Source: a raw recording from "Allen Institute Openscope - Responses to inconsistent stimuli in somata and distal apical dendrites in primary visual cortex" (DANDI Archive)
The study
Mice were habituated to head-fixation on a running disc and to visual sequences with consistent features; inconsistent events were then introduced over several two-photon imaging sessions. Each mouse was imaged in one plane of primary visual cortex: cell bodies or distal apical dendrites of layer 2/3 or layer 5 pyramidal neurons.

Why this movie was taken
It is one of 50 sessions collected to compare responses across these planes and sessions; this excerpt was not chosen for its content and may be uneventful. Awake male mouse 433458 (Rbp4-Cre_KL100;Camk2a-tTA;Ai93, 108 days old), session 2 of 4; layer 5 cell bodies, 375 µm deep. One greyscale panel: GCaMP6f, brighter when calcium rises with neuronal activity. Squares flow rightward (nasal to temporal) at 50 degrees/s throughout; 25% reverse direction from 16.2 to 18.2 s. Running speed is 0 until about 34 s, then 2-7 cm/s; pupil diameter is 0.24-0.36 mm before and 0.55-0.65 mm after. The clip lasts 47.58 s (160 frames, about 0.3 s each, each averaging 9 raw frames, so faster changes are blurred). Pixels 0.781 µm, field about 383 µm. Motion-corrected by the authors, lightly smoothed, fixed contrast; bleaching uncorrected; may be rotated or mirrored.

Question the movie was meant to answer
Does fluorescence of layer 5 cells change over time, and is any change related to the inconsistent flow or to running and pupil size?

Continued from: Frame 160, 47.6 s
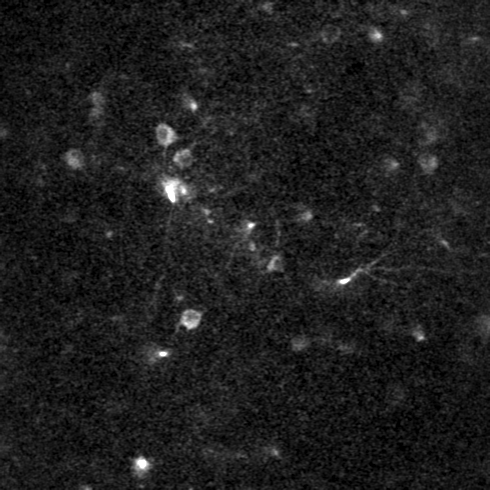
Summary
Layer 5 pyramidal neurons integrate local, feedforward and feedback input and send the result out of visual cortex. Spiking lets calcium into soma and dendrites, and GCaMP6f reports it with a lag. At 0.0 s a side neuron is finishing a strong burst; its dendrites clear by 0.6 s and its soma by about 3.6 s. Until about 33 s, while the mouse is still, cells fire sparsely and mostly out of step (lower paired soma at 2.1 and 26.0 s, triangular neuron at 12.0 and 15.3 s), including through the reversal (16.2-18.2 s). Small groups form at 25.7-26.3 and 28.4-29.3 s, as the pupil widens slightly. From about 33.5 s, as running begins, bursts become far more frequent and often light many dendrites, consistent with back-propagating spikes. Activity passes between cells: the neuron with the long process from 36.5 s, the side neuron again at 39.8 s, three central cells together at 42.2 s, their neighbour at 42.8 s, and a wedge-shaped soma overlapping one of them at 46.4 s. Most bursts last about a second. Arousal probably raises excitability, while each cell's inputs set its timing.

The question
The movie answers this partly. Fluorescence clearly changes: single cells brighten and fade throughout, and bright transients rise from about one site per frame before 34 s to between six and seven after it, even when each state is measured against its own baseline. The increase begins at 33.5-34.1 s, coinciding with running and a wider pupil, but with one bout and both changing together, I cannot separate them or prove cause. In another session of the same mouse, activity was higher during running and fell once it stopped, which supports the link; recordings of mostly still mice also show brief clusters, so running is not required. Cell rings change shape slightly with running, so small depth shifts may add to the increase, though lit dendrites and saturated somata beside steady rings favour real firing. In other work, running raises layer 5 activity in this area [PMC6974354]. The reversal evoked no clear shared response: small transients at 16.2, 16.5 and 17.7 s, and one at 18.3 s as consistent flow returned, resemble baseline events. One reversal cannot exclude weak or cell-specific responses, which need repeated trials and traces.

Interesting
1. The neuron with the long process stays saturated from 36.5 to 39.8 s, its process lighting twice (36.5-37.1 and 38.0 s), and then fades with a half-time of roughly two and a half seconds, against about half a second for the side neuron. Repeated, slowly waning firing is likely, though unusual calcium buffering could contribute. Confidence is moderate, because saturation hides detail. Unclipped traces with spike inference across running bouts would test it.

2. Neighbours near the central group tend to fire within half a second or so of each other: the lower paired ring and the wedge at 2.1-2.4 s, the upper paired ring then the irregular soma at 29.0-29.3 s, the irregular soma then its neighbour at 42.2-42.8 s, and the upper ring, wedge and lower ring at 46.1-46.7 s. A rough shuffle of event times suggests more than chance, but the cells were picked after seeing the movie and events are few. They may share input or excite each other locally. Confidence is low. Distance-dependent correlations against time-shuffled data would test for grouping; paired recordings or single-cell stimulation would test connections.

3. The side neuron bursts in both states, at 0.0 s with the mouse still and again at 39.8 s, and more weakly at 46.1 s, during running, with similar dendritic filling and clearance. Running may thus make such bursts likelier without changing their form, as coupling of soma and apical tuft is reported unchanged by locomotion [PMC6974354]. Confidence is low to moderate, from one cell and few bursts. Comparing burst rate and size across many still and running periods, with matched stimuli, would test this.

